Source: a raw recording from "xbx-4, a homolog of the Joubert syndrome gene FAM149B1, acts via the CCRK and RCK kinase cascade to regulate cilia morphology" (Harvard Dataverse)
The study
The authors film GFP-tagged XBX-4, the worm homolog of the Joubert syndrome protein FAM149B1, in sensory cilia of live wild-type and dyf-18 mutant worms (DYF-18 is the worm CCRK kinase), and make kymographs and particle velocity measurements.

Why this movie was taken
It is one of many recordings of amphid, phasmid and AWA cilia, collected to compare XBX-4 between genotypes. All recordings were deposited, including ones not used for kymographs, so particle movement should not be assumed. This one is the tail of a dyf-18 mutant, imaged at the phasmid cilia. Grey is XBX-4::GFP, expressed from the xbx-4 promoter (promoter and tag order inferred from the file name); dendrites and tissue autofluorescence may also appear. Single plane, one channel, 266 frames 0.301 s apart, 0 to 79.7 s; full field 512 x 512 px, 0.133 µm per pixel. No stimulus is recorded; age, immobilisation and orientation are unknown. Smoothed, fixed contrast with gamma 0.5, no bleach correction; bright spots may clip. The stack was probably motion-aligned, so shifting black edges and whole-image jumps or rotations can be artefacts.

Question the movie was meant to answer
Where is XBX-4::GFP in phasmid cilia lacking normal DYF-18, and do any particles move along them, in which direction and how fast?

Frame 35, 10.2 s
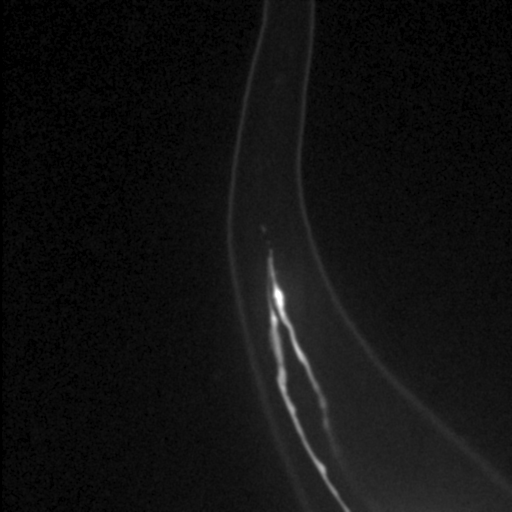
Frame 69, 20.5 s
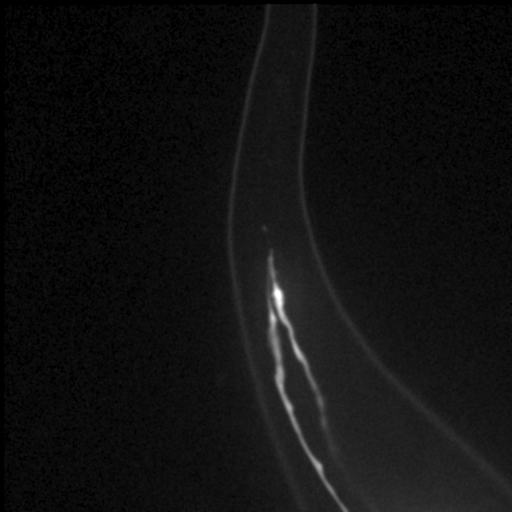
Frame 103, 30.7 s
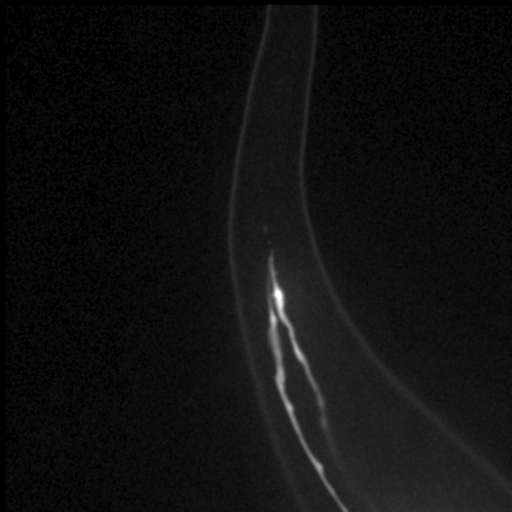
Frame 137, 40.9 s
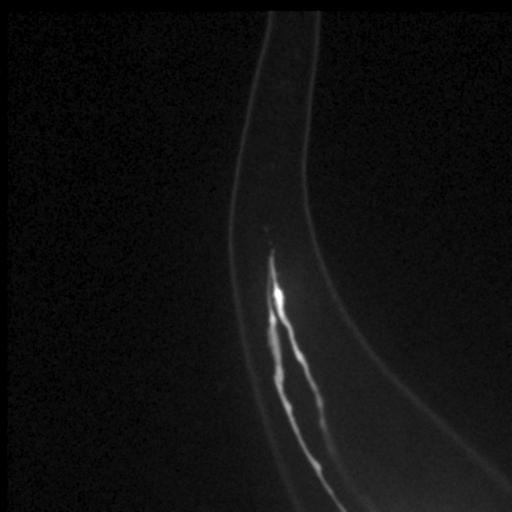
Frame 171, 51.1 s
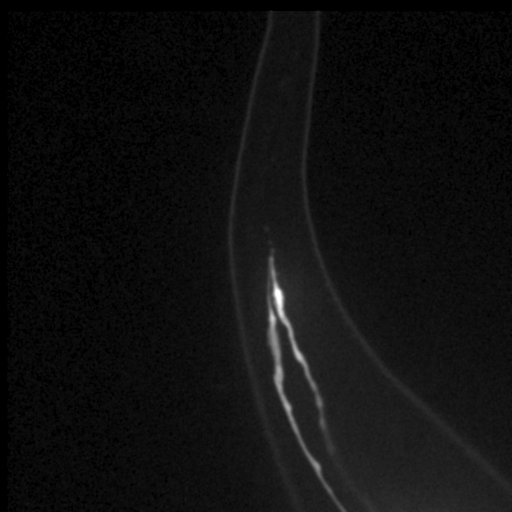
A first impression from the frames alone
An XBX-4-poor gap forms near the dendritic ending and drifts toward the cell body. A stretch about 1 µm long loses about a third of its signal, is deepest at 22-27 s, drifts bodyward at about 0.1 to 0.2 µm/s and fades by about 38 s, while the beads on either side stay put. This runs opposite to the ciliary particles and is confined to one dendrite, which a focus shift would not explain easily. A mitochondrion or large endosome leaving the periciliary region would displace cytosolic XBX-4 and look like this. A travelling constriction of the dendrite is the main alternative. Organelle departure from a ciliary base would be worth knowing about in a ciliary kinase mutant.

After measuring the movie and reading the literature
A dark gap drifts along one nerve ending
Once, in one of eight nerve-process traces from six movies, a patch of a worm tail dendrite 1-1.5 µm long dimmed just behind the nerve ending, moved about 1 µm toward the cell body in five seconds, stopped and faded; a bulky organelle pushing the glowing protein aside could explain it, but a local focus change has not been ruled out.

Two limits come first. There is no membrane or organelle marker, so the proposed cause cannot be tested here. And this segment is unusually sensitive to focus: the known focus step near 37 s alone changes it by 24-26%, against 4-5% at two positions on the shaft beyond.

Within those limits, the gap is there. In the pale, wide stretch behind the left dendrite's last bead, signal falls from about 16-19 s to roughly 0.7 of its usual value at 22-28 s. Compared with neighbouring times in a similar focus state, the local loss is 15-20%, not a third. The minimum waits near 2.5 µm, moves to about 3.6 µm between 22 and 27 s at roughly 0.21 µm/s, then stalls. It has largely filled by 31 s; the remaining broad dimness ends with the focus step.

Could processing have made it? Smoothing, gamma and my straightening act alike on all frames, and the gap is visible in three-frame averages of the unstraightened images. The alignment steps shift the segment along its axis by at most 0.06 µm in the moving phase, against 1.1 µm of travel. A search for travelling dips hit only this event: 8 of 8 hits in this dendrite, 0 of 6,492 overlapping windows in seven other traces. Its size depends on the reference: regressing out focus-like patterns leaves 11-14%, no deeper than residuals elsewhere, although the minimum still travels.

The cross-section at the gap is lower and broader. A travelling constriction should be narrower, so it is disfavoured. A central void about 0.2 µm in radius fits well, but simulated blur can also produce a lower, broader profile. The real focus step differs, since it dims the whole segment and hardly broadens it. I therefore put a bulky, protein-excluding organelle at about 50% and a local focus change at about 30%. Early one-sided loss leaves room for indentation by glia. Motion began about 2 µm from the bead centre, so departure from the ciliary base is not shown.

This is one event, in one of eight traces and one of six movies: none in three other dyf-18 movies or two wild types. Earlier, looser blob hits in the dyf-18 movies were noisy or step-linked and not inspected singly. Nothing supports a role for DYF-18.

The source paper could not be opened; its record describes ciliary particles only. Mitochondria moving both ways in worm dendrites are known from direct labelling (PMC7904166). At best this is an unlabelled view of ordinary organelle traffic in another neuron.

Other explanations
1. Local focus change in a dendrite that bends in depth, about 30%. For: this segment is demonstrably focus-sensitive (24-26% at a known step, against 4-5% at two positions on the shaft beyond), so steady beads do not exclude it; the onset at 15-18 s and the 24.1-27.4 s motion lie near alignment steps; blur can mimic the cross-section. Against: the known step dims the whole segment, not a moving 1-1.5 µm patch, with little broadening; the minimum keeps moving between steps (22-24 s; 24.7-27.1 s) and after focus regression.
2. Travelling constriction, about 7%. For: fixed-level width falls slightly. Against: simulated constriction with the same integral gives peak 0.85 and a narrower FWHM (0.94 to 0.86); observed is broader.
3. Indentation by sheath glia or sideways displacement, about 8%. For: at frame 74 the loss is one-sided and the peak is shifted 0.1-0.2 µm. Against: edges near normal by frame 84.
4. Moving depletion of XBX-4 itself, about 4%. No independent evidence.
5. Registration or noise alone, about 1%: shift is far too small and travelling hits occur nowhere else.

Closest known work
Nearest opened: PMC7904166 (passages). Labelled mitochondria move bidirectionally in C. elegans PVD dendrites. Same: organelle movement in a worm sensory dendrite. Differs: direct label, PVD, not near a cilium. What would be new is only an unlabelled shadow in a phasmid dendrite near its ciliary ending, if it is an organelle.
PMC5997755 (passages): dynein-dependent retrograde mitochondrial transport in worm touch neurons; different neuron, direct label.
PMC8492061 (passages): ectosomes bud from the periciliary compartment into glia; material leaves the neuron rather than moving down the dendrite.
PMC7105375 (one passage): axon widening as cargo passes, rat axons.
PMC7375809 (abstract only): RAB-11 endosomes at the tip of growing C. elegans dendrites.
No paper found reports a moving XBX-4-poor gap.

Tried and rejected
First fixed-background integration was contaminated by the neighbouring dendrite (negative values); redone from the free side. Centroid speed tracking diluted by stationary phases. Search for displaced mass: none clear. My first argument that steady beads exclude focus was dropped after the known focus step proved to act mainly on this segment. My first argument that a broader profile identifies a void was weakened because simulated blur does the same. Literature: ten searches, no direct match.

